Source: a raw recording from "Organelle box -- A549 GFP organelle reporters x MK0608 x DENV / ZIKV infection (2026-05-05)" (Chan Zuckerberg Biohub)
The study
Live human A549 lung adenocarcinoma cells carry one GFP organelle marker and one mCherry virus reporter. Wells combine infection (dengue or Zika) or no infection with MK0608, an inhibitor of viral genome replication, or its solvent DMSO.

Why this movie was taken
It is one of 15 fields of well E4 (Zika virus, DMSO, no antiviral), filmed alongside uninfected wells with DMSO (E2) or 30 µM MK-0608 (E3). It was not chosen for what it shows. Top left: GFP-SEC61B (endoplasmic reticulum), maximum projection that may not span the cells' full depth. Top right: label-free phase, one plane. Bottom left: mCherry pAL17, a Zika translocation sensor; from general knowledge, such sensors are anchored in the endoplasmic reticulum and are designed to enter the nucleus when cut by the viral protease. Bottom right: merge, GFP green, mCherry magenta. Spinning-disk confocal, 0.353 µm per pixel. Four frames at 0, 6, 12 and 18 h after the first; filming began a few hours after virus was added, dose not given. Cells may move, divide or detach unseen between frames. Gamma 0.7, fixed contrast, bright parts may saturate; no bleaching, drift or focus correction.

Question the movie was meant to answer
In a well given Zika virus without antiviral, do the sensor's location, the endoplasmic reticulum marker and cell shape change over 18 h, and if so when and in which cells?

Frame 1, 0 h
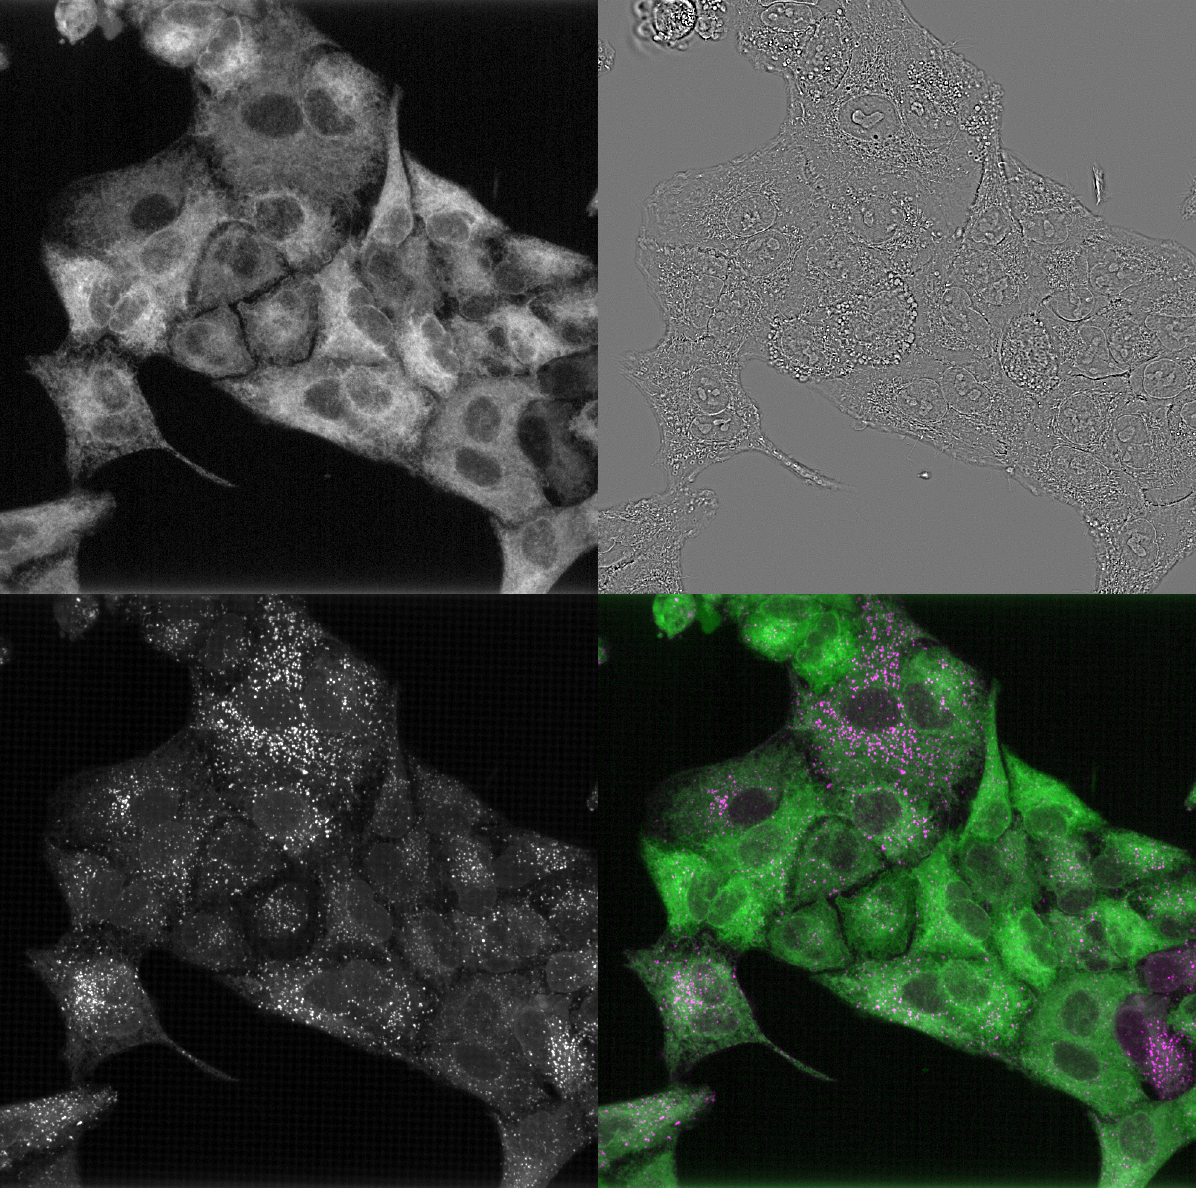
These A549 lung epithelial cells form a spread, attached sheet a few hours after Zika virus was added. SEC61B, a subunit of the ER translocon, marks the membrane that flaviviruses depend on: from other work, Zika translates its polyprotein at the ER, cuts it with NS2B-NS3 protease and remodels that membrane into replication compartments. The pAL17 sensor should be held on the ER until that protease cuts it, freeing mCherry to enter the nucleus. With only DMSO present, nothing blocks genome replication, so the experiment asks which cells build up enough protease to release the sensor, and whether their ER and shape then change.

For now, the cells show no clear sign of infection. SEC61B fills the cytoplasm as a reticulum and outlines many nuclear envelopes, with no obvious dense ER mass beside the nuclei. Its level varies between cells, and one neighbour almost lacks it, probably reflecting uneven expression. No nucleus stands out with strong mCherry; nuclei carry only a faint haze, while the bright sensor signal sits in cytoplasmic puncta. These are possibly lysosomes or aggregates, since mCherry resists lysosomal breakdown, so they need not report cleavage. Most cells are flat with distinct nucleoli; a few granular or rounded cells already exist, and infection cannot be assumed to be the cause.

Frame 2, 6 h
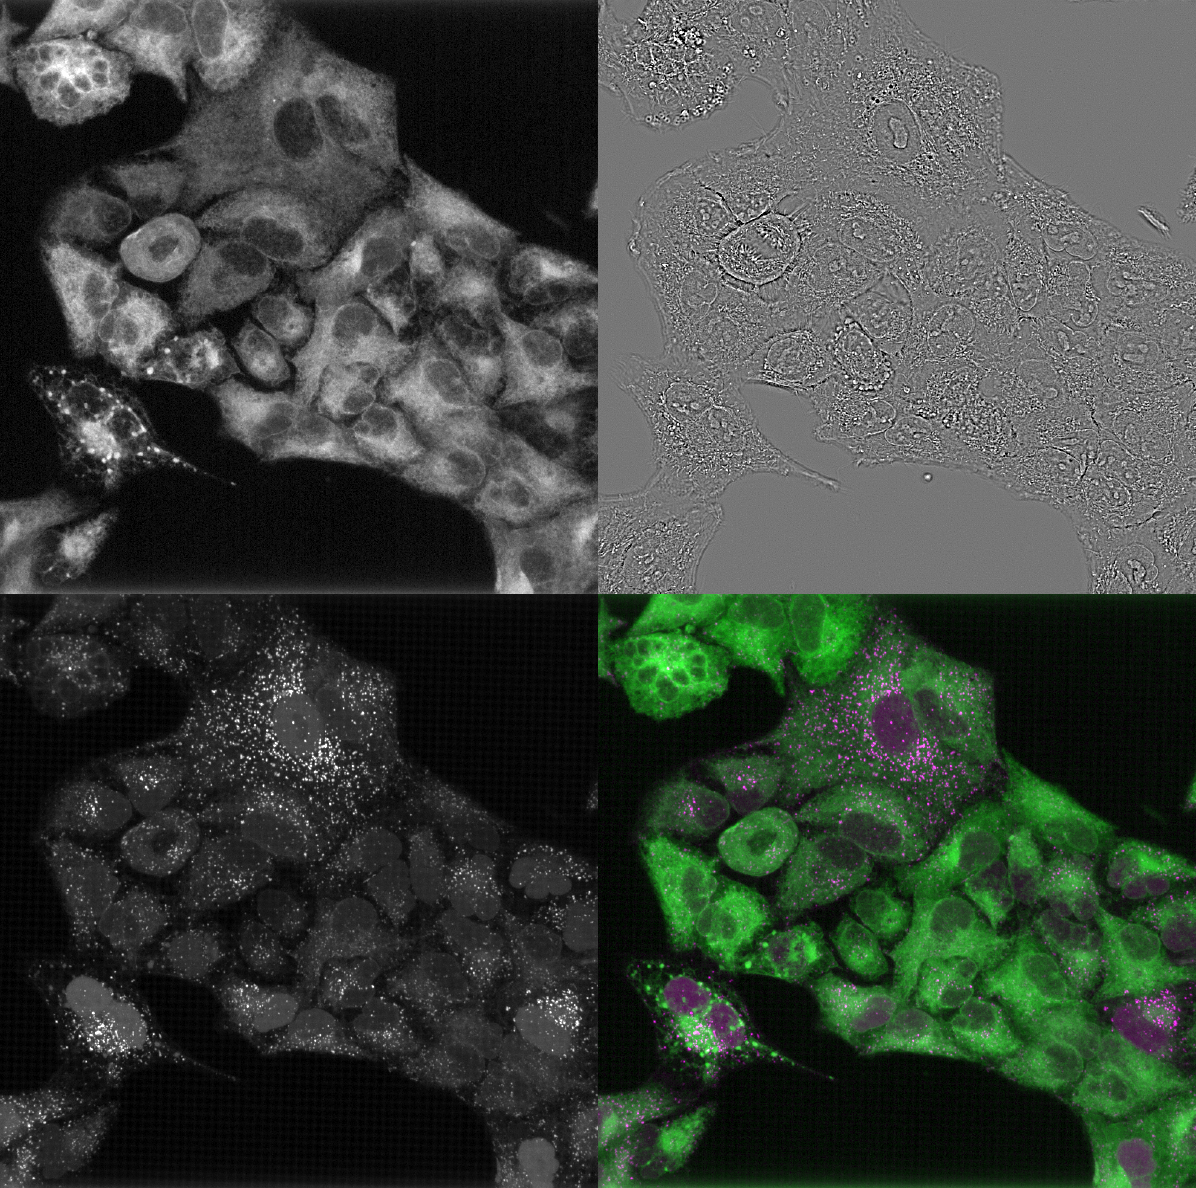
Some cells now appear to have enough viral protease to release the sensor. In the tailed cell at the sheet's edge, mCherry fills both nuclei equally, while SEC61B has collapsed from a reticulum into bright globules and a mass beside the nuclei. This fits Zika remodelling of the ER: in Zika-infected HeLa cells, scattered ER clusters of this kind hold viral replication proteins [PMC10754076]. ER stress could contribute. Its outline and tail persist, so it reorganised internally without rounding up.

The large cell at the top of the sheet also has a brighter mCherry nucleus, nearly double its 0 h level, but its ER is still a fine network. Sensor release therefore does not require visible ER collapse and may precede it. A few other nuclei brighten, including that of the SEC61B-poor cell, while most stay faint, probably reflecting unequal infection timing or dose.

Two smaller cells, one in the sheet near the tailed cell and one below it, have clumped SEC61B while their nuclei are no brighter than nuclei were at 0 h, so the two readouts are not tightly coupled. A rounded cell with retraction fibres and a plate-like structure in its central ER-free zone is probably in mitosis; rounded cells like it also occur in the uninfected wells, so its rounding need not be viral damage.

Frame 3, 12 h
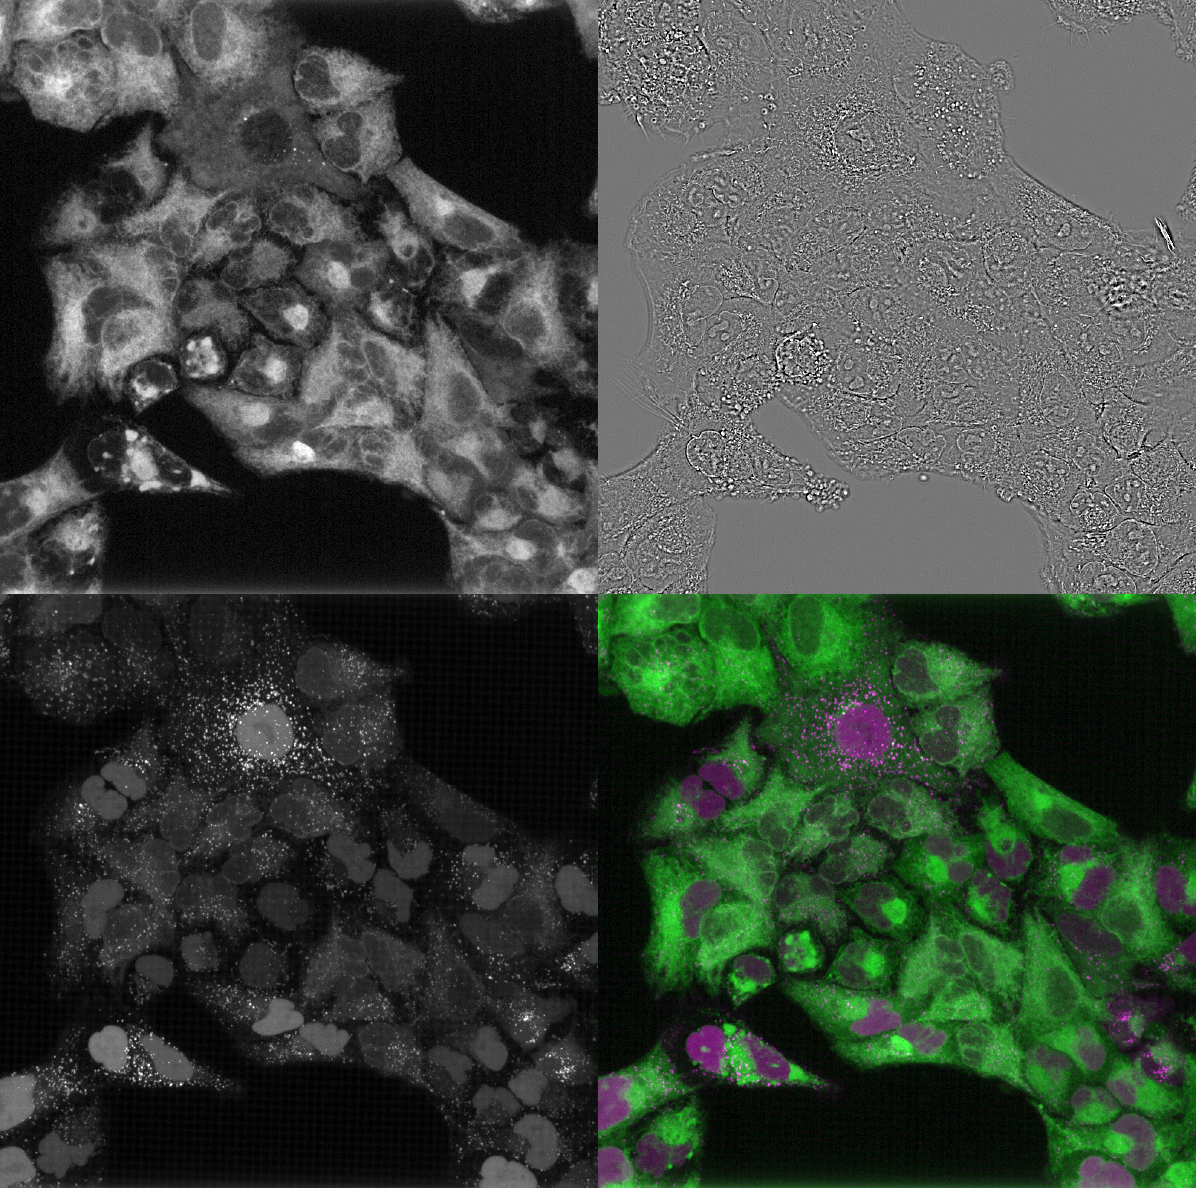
Viral protease now appears to be active in more of the sheet's cells, whether because virus has spread or because cells infected at the start have only now built up enough. About twice as many nuclei hold strong mCherry as at 6 h, and compact SEC61B masses beside nuclei have risen from about six to about seventeen, often with the nucleus curved around them. Uninfected fields filmed alongside have almost no such masses, so this fits Zika gathering ER membrane, which in Zika-infected A549 cells clusters with the replication vesicles on one side of the nucleus [PMC13288479]. SEC61B alone cannot show replication compartments.

The tailed cell has gone further: its scattered ER globules have given way to larger masses between two bright nuclei, as if clusters had merged, and its tail end is now granular and blebbed. The large top cell's nucleus has nearly doubled again and its puncta sit closer around it, yet its ER remains diffuse, so release can continue for hours without collapse. Conversely, some cells with dense ER masses have only modest nuclear mCherry, perhaps because they express little sensor.

Where the SEC61B-poor cell with the bright nucleus lay, two small SEC61B-poor cells now hold clustered puncta and mCherry spread through the whole cell. They are possibly daughters that have not re-imported freed sensor after division, or damaged cells with leaky nuclei; either way, a cell can lack a bright nucleus after release.

Cells with reticular ER and faint nuclei persist, so the response remains uneven. Most affected cells stay spread; only a few small ones with clumped ER are rounded, possibly from damage.

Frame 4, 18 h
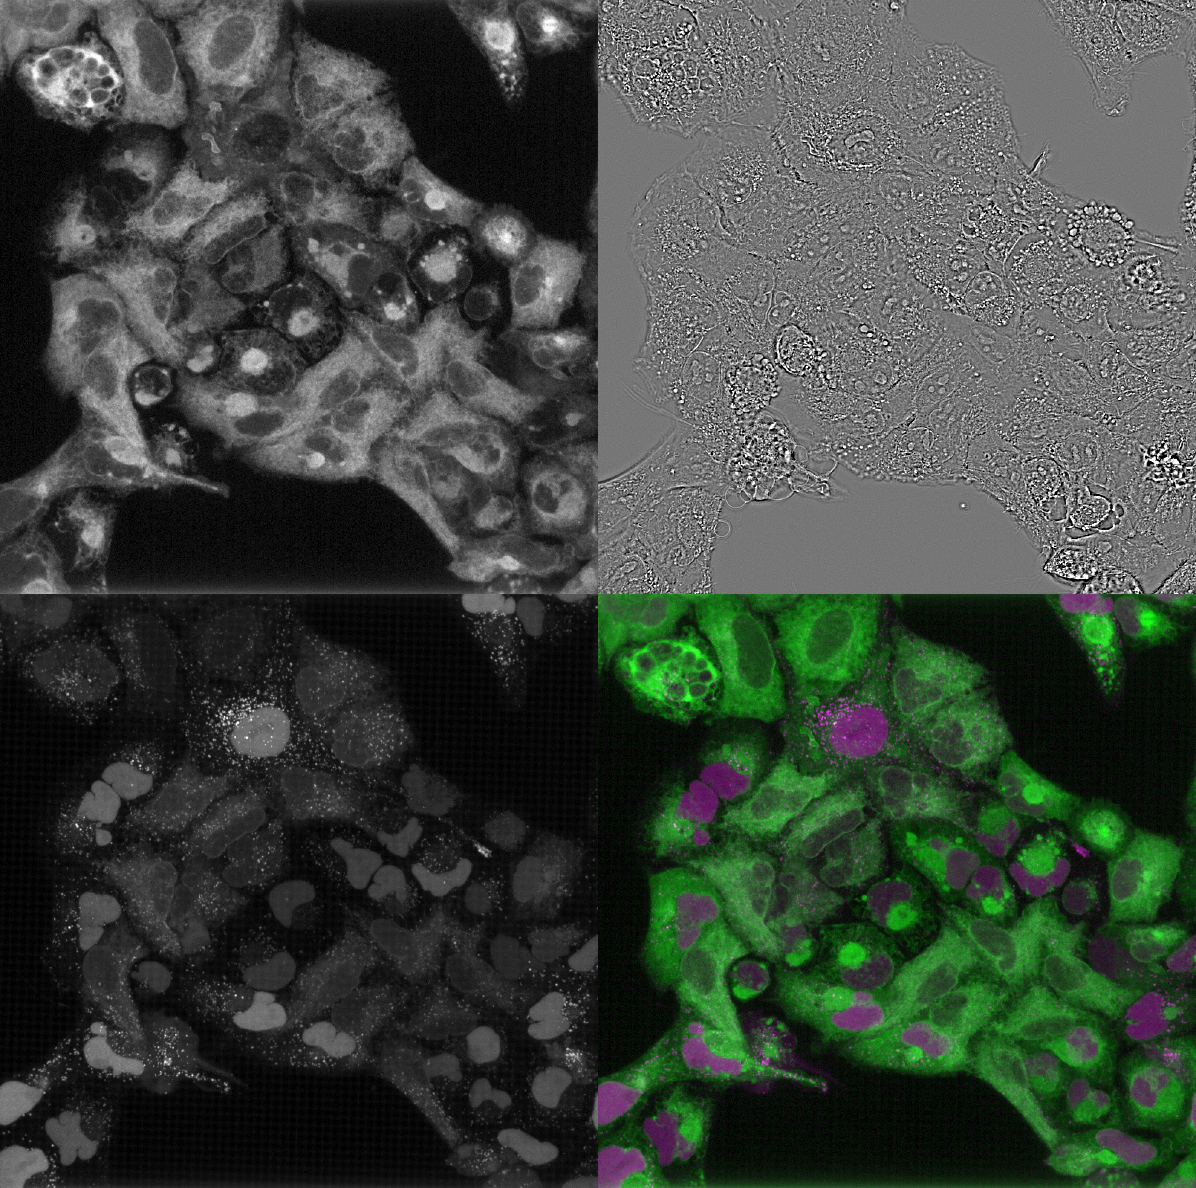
Zika's likely effects now extend from ER reorganisation to rounding and probable death in some cells. Where the tailed cell lay, a granular, rounded body with balloon-like blebs has appeared, its SEC61B mostly lost and its mCherry dim and diffuse, suggesting membrane leakage. Its identity is open. A bright nucleus beside it matches one of the tailed cell's two nuclei in place and brightness, but now lies in reticular ER that continues into a thin process along the old tail. Either a neighbour has spread into the site, or the two nuclei belonged to separate cells and only one died.

Elsewhere, ER masses are little more numerous than at 12 h but somewhat rounder, so in most responding cells the gathering of ER is holding rather than accelerating. One spread cell's nucleus forms a horseshoe around its mass, with small SEC61B globules at the mass's rim; the ring of blebs nearby belongs to a rounded neighbour with dense central ER and only a faint mCherry nucleus. The elongated cell on the sheet's outer edge, nearly reticular at 12 h, now has a compact mass too, with only modest nuclear mCherry, so conversion continues.

The large top cell keeps its bright nucleus, no longer rising, and mostly diffuse ER, but curled SEC61B-rich ribbons now lie beside the nucleus, possibly the start of reorganisation. Another cell's bright SEC61B surrounds many dark compartments, as it did at 6 and 12 h. Uninfected cells show similar clusters, so these are more likely nuclear lobes than a viral effect, though its brighter rims and small peripheral vacuoles are new. Many reticular cells persist, so the response stays uneven.

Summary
Zika makes and cuts its polyprotein at the ER. Its protease should also cut the ER-anchored pAL17 sensor and free mCherry to enter nuclei, so nuclear mCherry reports protease activity, while SEC61B shows how the ER is organised. At 0 h the ER was reticular, nuclei held only faint mCherry and most cells were spread. By 6 h a few nuclei had brightened, most clearly in the tailed cell, whose ER had already broken into globules and a juxtanuclear mass. By 12 h many cells had bright nuclei, compact ER masses or both; the masses had risen from about six to about seventeen. Secondary infection is possible, but late onset in cells infected at the start would look the same: a similar sensor in dengue-infected cells began to enter nuclei about 8 h after infection and reached half its maximum at about 14 h [PMC9640912]. By 18 h the masses were little more numerous but somewhat rounder, and several cells had rounded or blebbed. A granular, leaky body lay where the tailed cell had been, but a bright nucleus beside it could also come from that cell, so its fate is unsettled. Other cells kept a reticular ER and faint nuclei throughout.

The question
Largely answered. All three readouts changed, in a subset of cells. Comparing 0 h with 6 h shows the first nuclear sensor and ER collapse; 12 h shows both in many cells; 18 h shows most of the rounding and blebbing. The order is not fixed: the large top cell had a bright nucleus from 6 h but kept a mostly diffuse ER to 18 h, gaining only a few SEC61B-rich ribbons, while other cells had dense ER masses with modest nuclear mCherry. Six-hour gaps prevent exact onset times and secure tracking. A second field of this well responded in the same way. Four uninfected fields, three with DMSO and one with MK-0608, kept a reticular ER with almost no compact masses, and their mCherry stayed mainly in puncta without strongly filled nuclei. The two fluorescent changes therefore go with virus. Cell shape is weaker evidence, because uninfected wells also contain rounded mitotic cells and cells with beaded margins. An infected, MK0608-treated well would show whether genome replication is needed.

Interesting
1. Nuclei indent or curve into horseshoes around ER masses (12 and 18 h). The mass, or cytoskeleton gathered around it, may press on the nucleus. In infected A549 cells such clusters sit at the microtubule-organising centre inside a vimentin cage, and fail to form without microtubules [PMC13288479], whereas in HeLa cells their movement did not need microtubules [PMC10754076]. The shape is clear, the cause uncertain. Test with tubulin, vimentin and lamin imaging, plus microtubule or dynein inhibition before and after the mass forms.

2. A SEC61B-low cell with clustered puncta at the sheet's outer edge at 0 h is replaced by two small puncta-bearing cells at 6 h, and paired bright nuclei lie there at 12 and 18 h. These may be sisters that inherited similar viral loads and released sensor together. A second SEC61B-poor cell, bright-nucleated at 6 h, is replaced at 12 h by two cells with diffuse mCherry, so division may also disperse freed sensor for a time. Confidence is low to moderate, as no division was seen in either. Test by imaging every 10 minutes and comparing onset in sisters and unrelated neighbours.

3. One cell near the top of the field has many SEC61B-bounded dark compartments at 6, 12 and 18 h, with faint mCherry. Uninfected cells show similar clusters, so nuclear lobes or micronuclei from failed mitosis are now more likely than virus-induced vacuoles, although its rims brighten and small vacuoles appear around it by 18 h. Their persistence is fairly clear, their identity unproven. Test with DNA and lamin stains and viral RNA labelling.

